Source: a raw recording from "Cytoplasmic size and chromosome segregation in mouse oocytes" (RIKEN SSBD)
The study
The authors artificially halve or double the cytoplasm of mouse oocytes, film controls alongside, and ask whether cytoplasmic size affects the acentrosomal spindle and chromosome segregation in meiosis I.

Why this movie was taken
It is one of many recordings made to compare oocytes of different cytoplasmic size; it was not chosen for what it shows and may be uneventful. Whether this oocyte was halved, doubled or a control was not recorded, nor was its stage at the first frame. Left: confocal fluorescence, a maximum projection of 11 planes 4 µm apart, so depth is lost. The archive names no markers; green (EGFP) is probably spindle microtubules and magenta (mCherry) probably chromosomes, both inferred. Right: transmitted light, middle plane only. There are 200 frames about 5.04 min apart, from 0 to 1003 min; the field is 53 µm wide (0.119 µm per pixel in the source). Jumps of the whole field are probably the microscope re-centring. Images are smoothed, gamma 0.8, with one fixed contrast per channel, so a weak channel can show mostly background; bleaching is uncorrected. 19 missing frames are black.

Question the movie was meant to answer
How do the spindle and chromosomes behave over time in this oocyte, and does that depend on cytoplasmic size?

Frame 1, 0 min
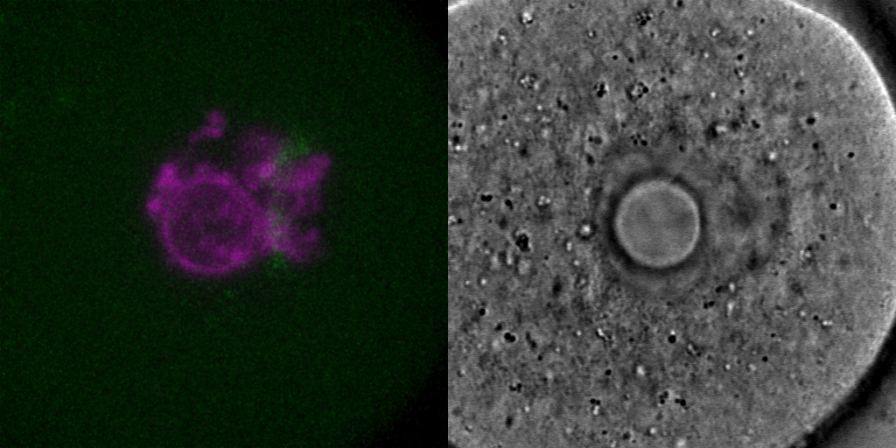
This is a fully grown mouse oocyte at the start of meiosis I, still at or very near the germinal vesicle stage. Its large nucleus holds paired homologous chromosomes (bivalents) and a compact nucleolus. In mouse oocytes, Cdk1 activation breaks down the nuclear envelope and disperses the nucleolus. Without centrioles, many microtubule-organizing centres and chromosome-driven nucleation then build a spindle, which becomes bipolar over hours, aligns the bivalents, moves to the cortex by actin-based forces and segregates homologues into a polar body. The experiment asks whether cytoplasmic volume, which sets the supply of spindle material and dilutes nuclear factors, alters spindle assembly and segregation fidelity.

Here the nucleolus is still intact, a smooth sphere about 10 µm across. Chromatin (inferred marker) rims it, as in the surrounded-nucleolus state typical of competent oocytes, and extends to one side as condensed clumps. A granule-free zone around both marks the nuclear territory, but its edge is too faint to say whether the envelope has begun to open. The probable microtubule signal is weak and diffuse, apart from faint patches beside the chromatin clumps, perhaps organizing centres at the nuclear surface; no spindle exists yet. The cell extends beyond the field, so its size class cannot be judged.

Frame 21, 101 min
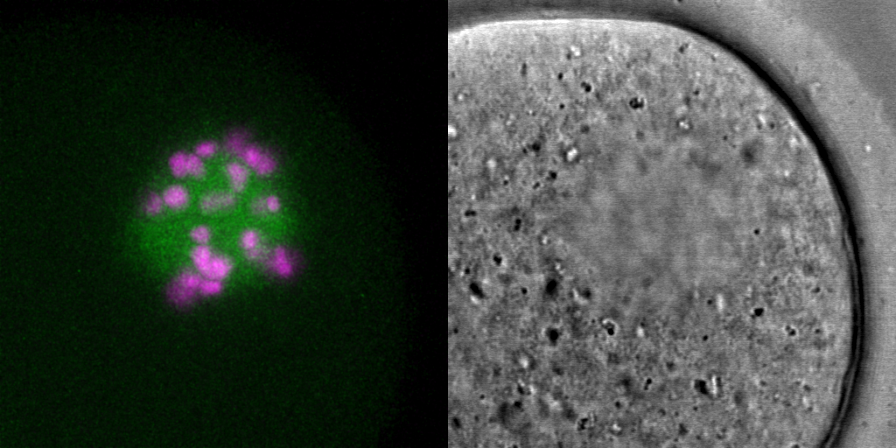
The oocyte has broken down its nucleus and is now in prometaphase I, building a still apolar ball of microtubules. The nuclear territory keeps a smooth rim at 5 min, turns ragged at 10 min with the nucleolus still present, and by 15 min the nucleolus has vanished and chromatin has drawn inward, so envelope breakdown falls at about 10 min. The chromosomes then condense into a compact cluster by 35 min. Microtubule signal beside them is faint until about 30 min, rises from 35–40 min and is near its full strength by 50–55 min, as the cluster opens; by 66–86 min separate chromosome bodies, probably bivalents, surround a microtubule mass.

At 101 min they are spread over a ball about 20 µm across, many at its rim. In mouse oocytes, Ran-GTP around chromatin and organizing centres promote this assembly, and kinesin-4 motors help push chromosome arms outward; the same is likely here. Neither two poles nor an equatorial plate is evident. The surrounding cytoplasm remains granule-poor, suggesting that the growing spindle region excludes larger organelles.

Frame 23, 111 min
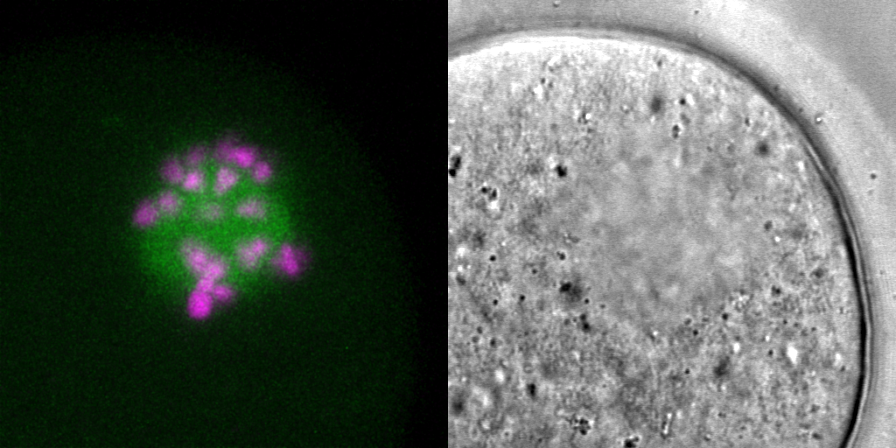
The oocyte remains in early prometaphase I, with its chromosomes held on an apolar microtubule ball that stays about 20 µm across and shows no clear elongation or poles. The probable bivalents shift only by a micrometre or two relative to one another, and most keep their places. A group on one side stays clustered, and one body remains at or just beyond the edge of the microtubule signal. This suggests slow repositioning along the ball's surface rather than strong poleward pulling.

In mouse oocytes, stable end-on kinetochore attachments form hours later, and chromosomes first gather into a belt around the early spindle. Whether such a belt is beginning here cannot be told, because the projection flattens chromosomes on the ball's near and far faces onto its middle.

Granules outside the spindle region change places between frames, while the zone around it stays largely clear. Cytoplasmic stirring, probably actin-driven, could contribute, but so could small focus shifts.

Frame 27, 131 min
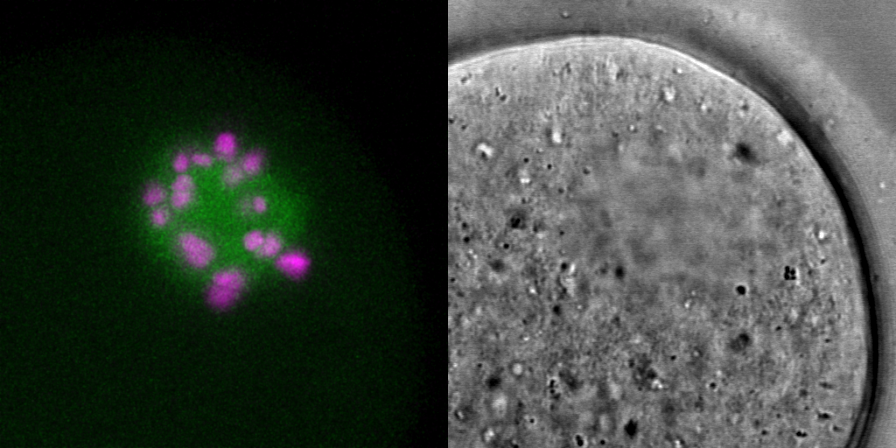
The oocyte is probably gathering its bivalents into a prometaphase belt, the ring that forms around the early spindle in mouse oocytes before alignment. At 111 min several chromosome bodies overlay the middle of the microtubule ball. By 131 min, with most of the change after 121 min, nearly all lie around its rim and the centre holds only microtubule signal. Chromosomes scattered over a whole sphere should still project onto its middle, so the empty centre favours a belt seen roughly along its axis. Rotation of the spindle could also reveal this view, and the transmitted-light focus shifts too.

The clustered group has partly separated into two masses, as expected if arm-pushing forces spread bivalents outward. The ring stays about 20 µm across and the ball has not visibly elongated. If the belt is end-on, however, developing poles would lie along the line of sight, so the earlier "apolar" reading is less secure.

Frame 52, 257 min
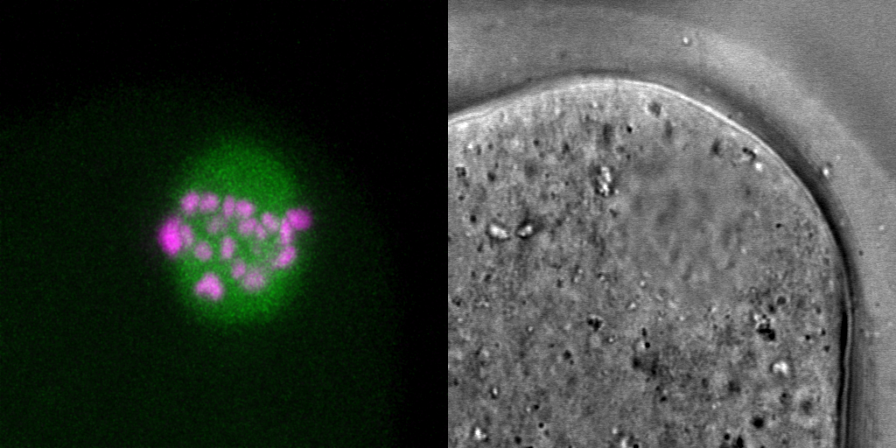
The oocyte has turned its microtubule ball into an elongated, probably bipolar spindle and is gathering its chromosomes around the middle. The empty-centred ring at 131 min did not last: by 151 min chromosomes again overlay the middle, so my belt reading was premature or depended on viewing angle.

By 171–192 min the spindle has stretched to about 27 by 17 µm, leaving one end largely chromosome-free. In mouse oocytes, kinesin-5 sliding and sorting of organizing centres drive this elongation, probably here too. The spindle then turns relative to the cell outline. By 237 min the chromosomes form an oblique band, and by 257 min a broad zone about 11 µm deep, with microtubule caps on both sides. This suggests congression without a tight metaphase plate, though a tilted belt would also look broad. Tilt could likewise explain the apparent shortening to about 22 µm.

The spindle now lies nearer the cortex, about 5 µm away in projection versus roughly 10 µm before. Focus shifts and lost depth leave true migration uncertain.

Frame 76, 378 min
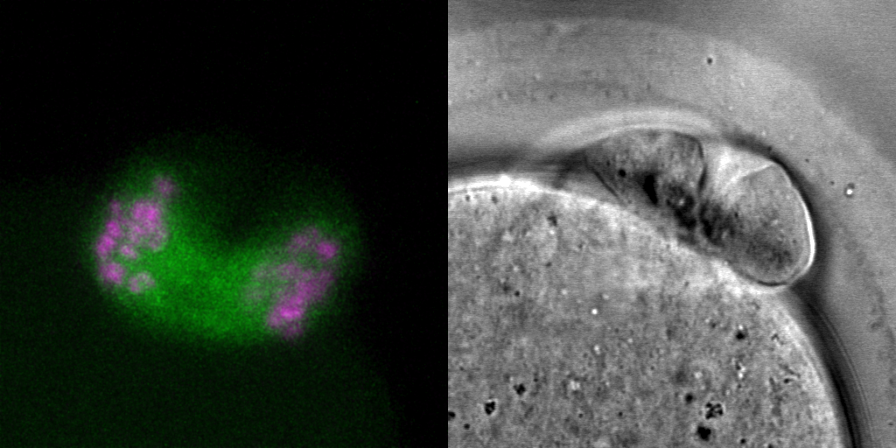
The oocyte has entered anaphase I and then begun reshaping its cortex, probably toward polar-body extrusion. From 277 to 318 min about 20 probable bivalents spread over a round spindle some 18 µm across; by 358 min they form a band on a bipolar spindle about 27 by 17 µm. The spindle was therefore probably viewed end-on and then turned side-on, so the apparent shortening at 257 min was likely tilt.

The chromosome zone still looks broad and uneven at 368 min, though tilt may widen it. By 373 min two groups lie about 12 µm apart in a lengthened spindle, with some bodies still between them, and by 378 min they are about 20 µm apart, linked by a curved microtubule midzone without obvious laggards. Anaphase thus starts between 368 and 373 min. In mouse oocytes APC/C activates separase, which cleaves arm cohesin.

The cell outline over the spindle is still smooth at 373 min; a two-lobed outgrowth appears only by 378 min, after the chromosomes have parted. That order fits work in which Cdk1 inactivation triggers both anaphase and membrane protrusion [PMC6168559]. Chromatin-derived Ran-GTP can attract the cortex, and a spindle lying along it could produce two bulges. The lobes' relation to each chromosome group is unclear in this projection, and completed cytokinesis is not shown.

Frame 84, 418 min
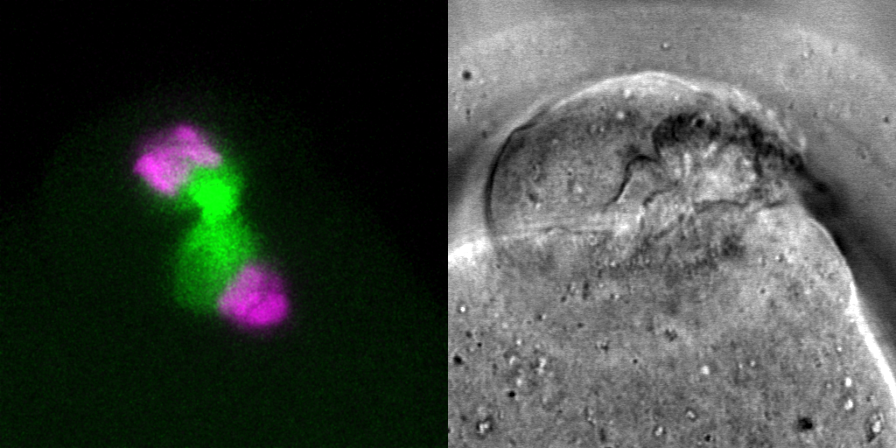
The oocyte completes anaphase movement, then rapidly commits one chromosome set to a prospective polar body. From 378 to 403 min the sets move apart from about 20 to 26 µm and compact into dense masses without obvious laggards. The curved midzone narrows and its microtubule signal brightens, probably through antiparallel bundling and sliding by PRC1 and kinesins.

Up to 403 min each set projects onto its own cortical lobe, clarifying the relation left open earlier and supporting a spindle lying along the cortex. By 413 min symmetry has broken: one lobe remains around the outer set, while the other has largely merged back into the oocyte contour and its set lies inside. The spindle has straightened and turned inward, and by 418 min its waist is only 3–4 µm wide, with very bright microtubules beside the outer set.

This fits actomyosin ring ingression around the midzone, probably helping to rotate the spindle. Tilt may contribute to the projected shortening to about 18 µm; final severing is not shown.

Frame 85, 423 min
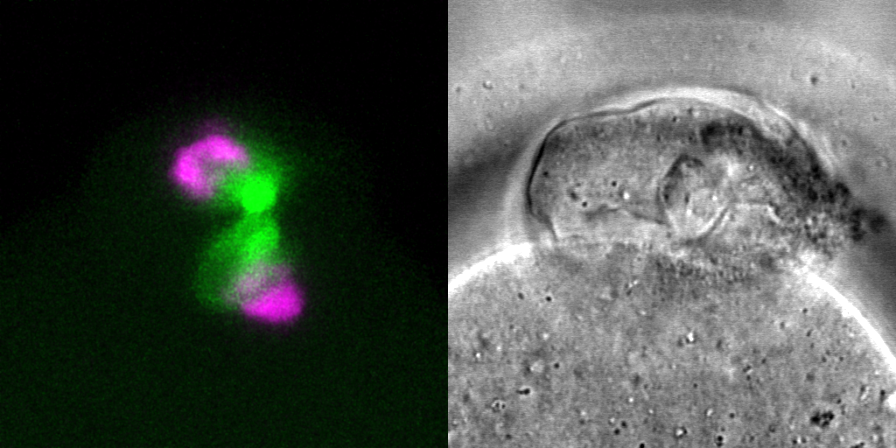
The oocyte is narrowing the neck between itself and a prospective polar body, and its midzone is condensing toward a midbody-like structure. The brightest microtubules draw into a compact, rounded body about 4 µm across, just outside a spindle waist of roughly 3 µm. A curved, membrane-like outline projects around this body, and the main cell now has a smoother, rounder contour beneath a broad cap. These changes fit continued actomyosin ring closure, bundling microtubules probably held together by PRC1 and centralspindlin. A fine cytoplasmic bridge could remain, so abscission is not shown.

The chromosome sets stay about 18 µm apart, so anaphase elongation has stalled or is hidden by tilt. The outer set now looks like a horseshoe opening toward the microtubules, possibly a ring of chromosomes seen obliquely. In the inner half-spindle, microtubules concentrate into a strand from the waist to its chromosomes, which could reflect asymmetric bundling or rotation. No lagging chromosome is evident.

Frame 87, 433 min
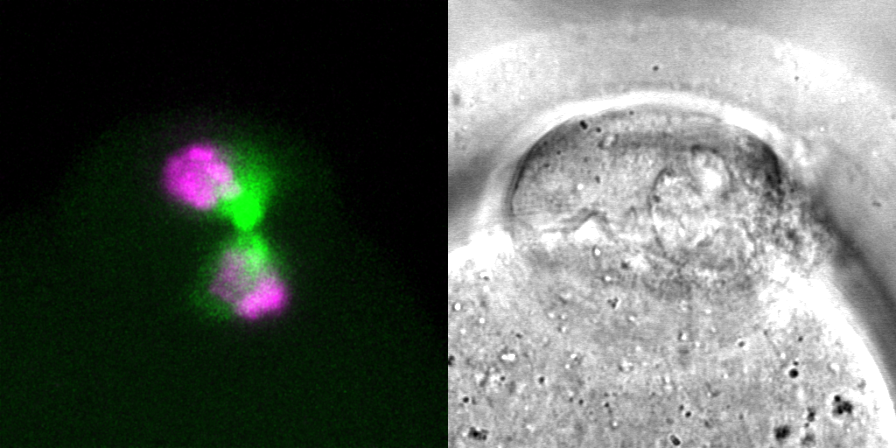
The oocyte is tightening the connection to its prospective polar body, moving from late anaphase toward telophase I. The spindle waist thins steadily from about 3 to 1.5 µm, and the bright microtubules on its outer side taper into it, giving an hourglass. This fits further ring closure squeezing the midzone. A boundary still separates the broad, rounded cap from the main cell, but the microtubules cross it, so abscission has not been shown.

The chromosome sets draw together in projection, from about 17 to 15 µm. Nearly all of this comes from the inner half-spindle, which shortens and loses its broad fan of microtubules while the outer half keeps its length. Disassembly there could let the oocyte's chromosomes settle toward the cortex, though tilt could also foreshorten that half. The inner set looks uneven, with a fainter part nearer the waist, but no isolated laggard is apparent.

The outer set closes from a horseshoe through a ring to a filled disc about 7 µm wide, probably from compaction or turning; it is too early to call a nucleus.

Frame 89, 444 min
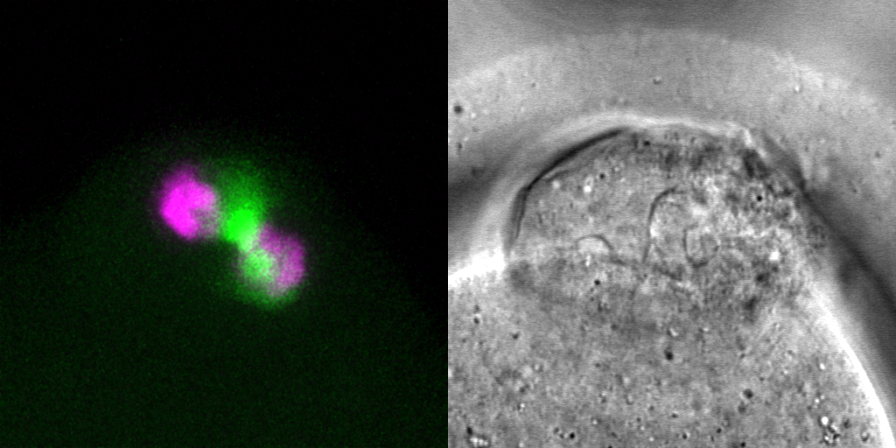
The oocyte keeps both chromosome sets tethered across an unfinished division while the late-anaphase/telophase spindle swings and tilts. The line joining the sets turns steadily by about 30° in projection. Their separation falls from about 14 to 12–13 µm, nearly all by 438 min. Cortical contraction around the neck probably drives this turning.

The inner set opens into a ring, then a crescent, with microtubules inside its hollow and a faint microtubule fringe beyond it by 444 min. This suggests that the inner half-spindle persists and is seen more end-on, so tilt now explains its shortening better than the disassembly I proposed. The fringe could also be early microtubule nucleation for meiosis II. The outer set shows a notch again, so its filled disc was probably a viewing effect.

The densest midzone microtubules shrink somewhat, perhaps as the bundle loosens or tilts. The waist narrows no further, and the inner set now projects near the cap's base. Abscission and the sets' final partition therefore remain unresolved.

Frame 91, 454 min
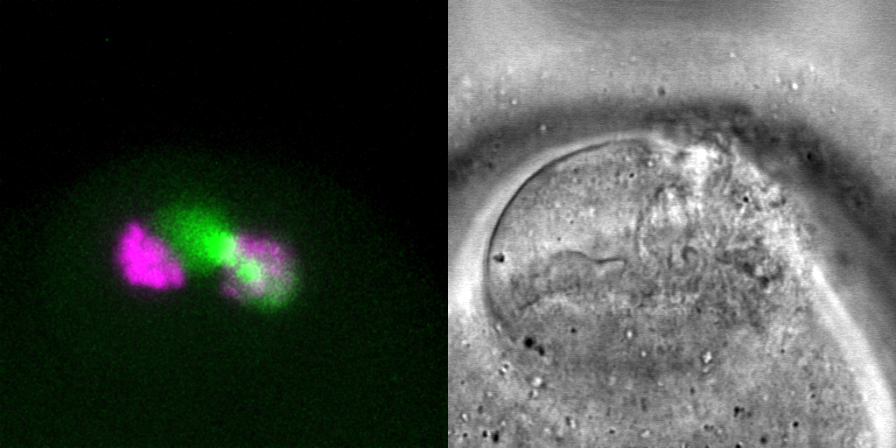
The oocyte keeps swinging its late-anaphase/telophase spindle without visibly severing it. The axis joining the chromosome sets turns about another 30°, split fairly evenly between the two intervals, while their separation stays near 13 µm. The inner set moves little relative to the cap, whereas the outer set sweeps roughly 5 µm toward the cap's base and now projects over its membrane-like boundary. Contraction of the cortex around the neck may lever the spindle, though rolling of the whole cap could look similar; the cap also rounds up. The outer set's final partition is therefore less certain than I implied.

The outer half-spindle loosens into a broad fan beside its chromosomes, while dense microtubules retreat to the waist. Inside the inner set they condense into a focus under 3 µm across, giving two bright knots flanking a 1.5 µm neck. This probably reflects midzone bundles compacting toward a midbody as other microtubules depolymerize. A faint fringe persists beyond the inner set, still compatible with either residual half-spindle or new meiosis II nucleation.

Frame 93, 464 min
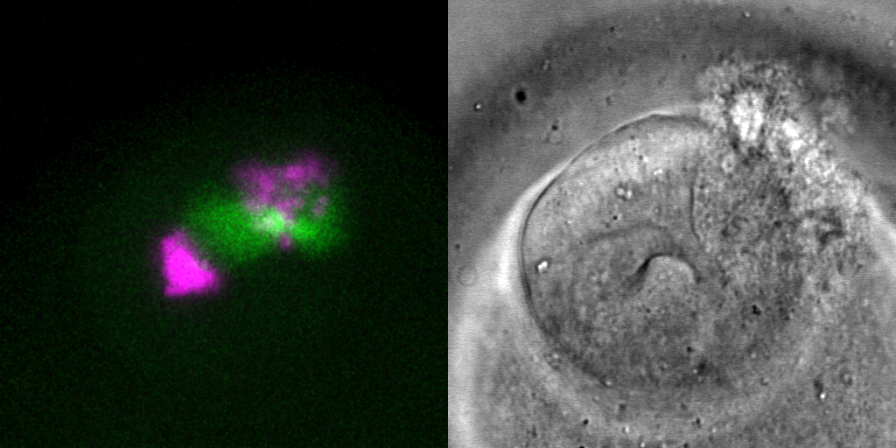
The oocyte is loosening the compact telophase arrangement of its inner chromosomes and remodelling the microtubules, perhaps beginning the transition to meiosis II. The inner set has opened from a crescent into an irregular cluster about 12 µm wide with separate bodies, while the outer set stays a dense mass. In mouse oocytes, Cdk1 reactivation keeps chromosomes condensed and lets a new spindle form without interphase. Tilt could also spread the inner set in projection, and a small body near the midzone is not proof of lagging.

The two bright knots and narrow waist have given way to a dimmer, broader band about 19 µm long, running from the outer set past the inner cluster. This weakens my reading of steady compaction toward a midbody; old midzone and new nucleation cannot be separated.

The axis turns about 45° further. Membrane-like arcs project between the sets, yet a rounded outline roughly 34 µm across surrounds both; with the focus changed, partition and abscission remain unresolved.

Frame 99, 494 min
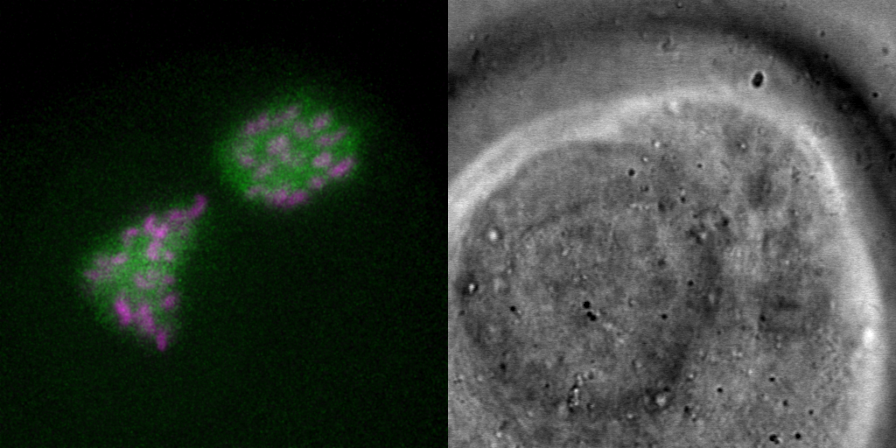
The oocyte has left telophase I and entered prometaphase II: the shared midzone breaks down and each chromosome set gathers its own microtubules. The bridge fades through 474 min, is barely traceable at 479 min and is absent by 489 min, so the last note's broad band was probably old midzone plus a new inner array.

The inner set leads, spreading over a microtubule mass about 21 by 11 µm at 479 min that rounds to about 16 by 12 µm, with roughly 20 bodies (probably dyads) and no clear poles. The stray body rejoins it, arguing against a laggard. The outer set opens from 474 min into an 18 µm triangular array. High Cdk1 and chromatin-driven nucleation probably act in both.

At 489 min the outer set projects inside a rounded cell about 32 µm across, and the inner set at its edge. This is probably the polar body, now seen nearly face on: in profile at 428–433 min the cap was a similar 34 µm wide but only about 18 µm thick, so a flattened cell fits better than a sphere of that diameter. The sets' centres now lie about 22 µm apart, but abscission itself is not resolved.

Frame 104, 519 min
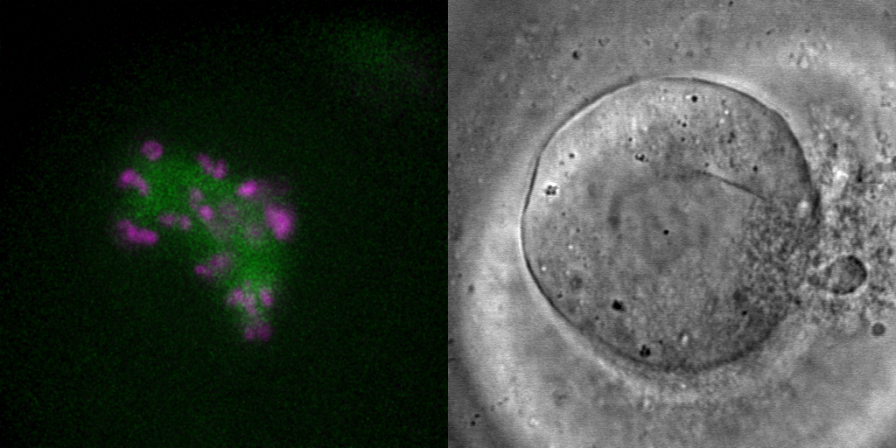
The oocyte is probably organizing a bipolar meiosis II spindle, while the chromosomes in its sister cell remain disordered. Through 504 min the inner dyads are scattered across a rounded microtubule mass. By 509 min they crowd toward one side, and by 514 min they form a loose band across an array about 22 by 13 µm with unequal microtubule caps. This suggests pole formation with congression under way, though a turn of the spindle could reveal a similar view. At 519 min the field and focus jump leaves this spindle almost outside the imaged depth; its dimming is not disassembly.

The outer array stretches into three arms about 24 µm across, with several chromosomes at the tips. That differs from a tripolar spindle with chromosome-free poles, and suggests microtubules are pushing chromosomes outward without aligning them.

The sets drift from 22 to about 28 µm apart by 514 min, with no visible bridge. The smooth, 35 µm rounded cell encloses only the outer set in projection, strengthening the case that this is a separate polar body, although a fine bridge could escape detection. It is broad when seen face on, but without its depth its volume cannot be judged.

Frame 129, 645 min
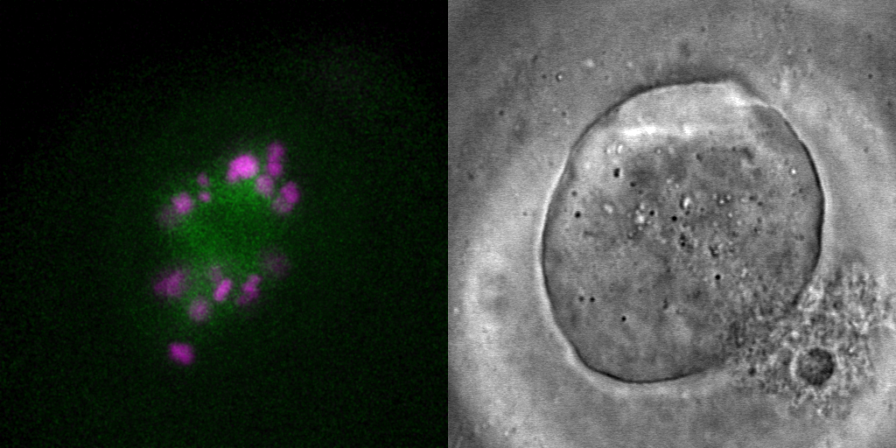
The oocyte has built an ordered meiosis II spindle, while its sister cell, the probable polar body, loses its three-armed array without making a clear bipolar one. The sister's arms draw in through 559 min, and by 585–605 min most chromosomes ring a shared microtubule core. The ring then resolves into two loose groups about 13–14 µm apart at 645 min. Anaphase is unlikely: the gap grows from the ring's emptying flanks, without a bundled midzone, and a lone body stays about 5 µm beyond one group. Chromosome-arm ejection without stable biorientation, or a turning ring, fits better. The microtubule core keeps its strength, so this is rearrangement within a prolonged prometaphase-like state.

From about 595 min the sister cell's surface turns lobed, with a granule-poor cap on the side facing the upper group. Chromatin-induced actomyosin remodelling is probable, although blebbing or rolling could look similar.

The oocyte's own array is back within the imaged depth from about 549 to 600 min, outside the sister's outline. At 575–580 min its chromosomes form a compact band across the middle of an oval array, with microtubules on both sides: a bipolar spindle with its chromosomes gathered near the equator. By 595 min one side looks much brighter, probably through tilt or depth, and the fading after 600 min reflects lost depth.

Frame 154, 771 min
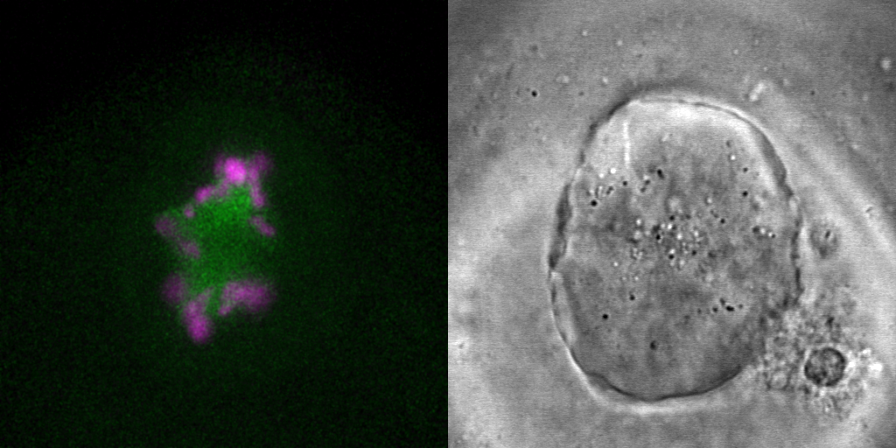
The sister cell, the probable polar body, holds its chromosomes in a prolonged meiosis II-like state for most of this interval, then begins to stretch its microtubule array. The two groups stay roughly 12–14 µm apart around the same core, closest at about 12 µm near 720–730 min. The lone body draws in by 731 min and joins the nearer group, while other bodies reoccupy one flank, restoring a partial ring. This strengthens the case against anaphase until then and suggests slow repositioning by pushing and weak attachments. Cytostatic arrest by Emi2 holds Cdk1 high in mouse eggs and could sustain this state, but the movie cannot separate it from checkpoint arrest.

From about 756 min the core lengthens and narrows, reaching about 19 by 10 µm by 771 min against 16 by 13 µm at 721 min, and the groups move from 12 to about 14 µm apart. This could be late bipolarization, the first step of an abnormal anaphase, or a turning array; the bodies also look more elongated.

The cortex changes too. Shallow dents appear from 665 min, and from 731 min the surface becomes wrinkled. The cell narrows from about 33 to 29 µm while its length stays near 36 µm. Uneven actomyosin contraction is likely, though volume loss, early degeneration or rolling could contribute. No furrow forms.

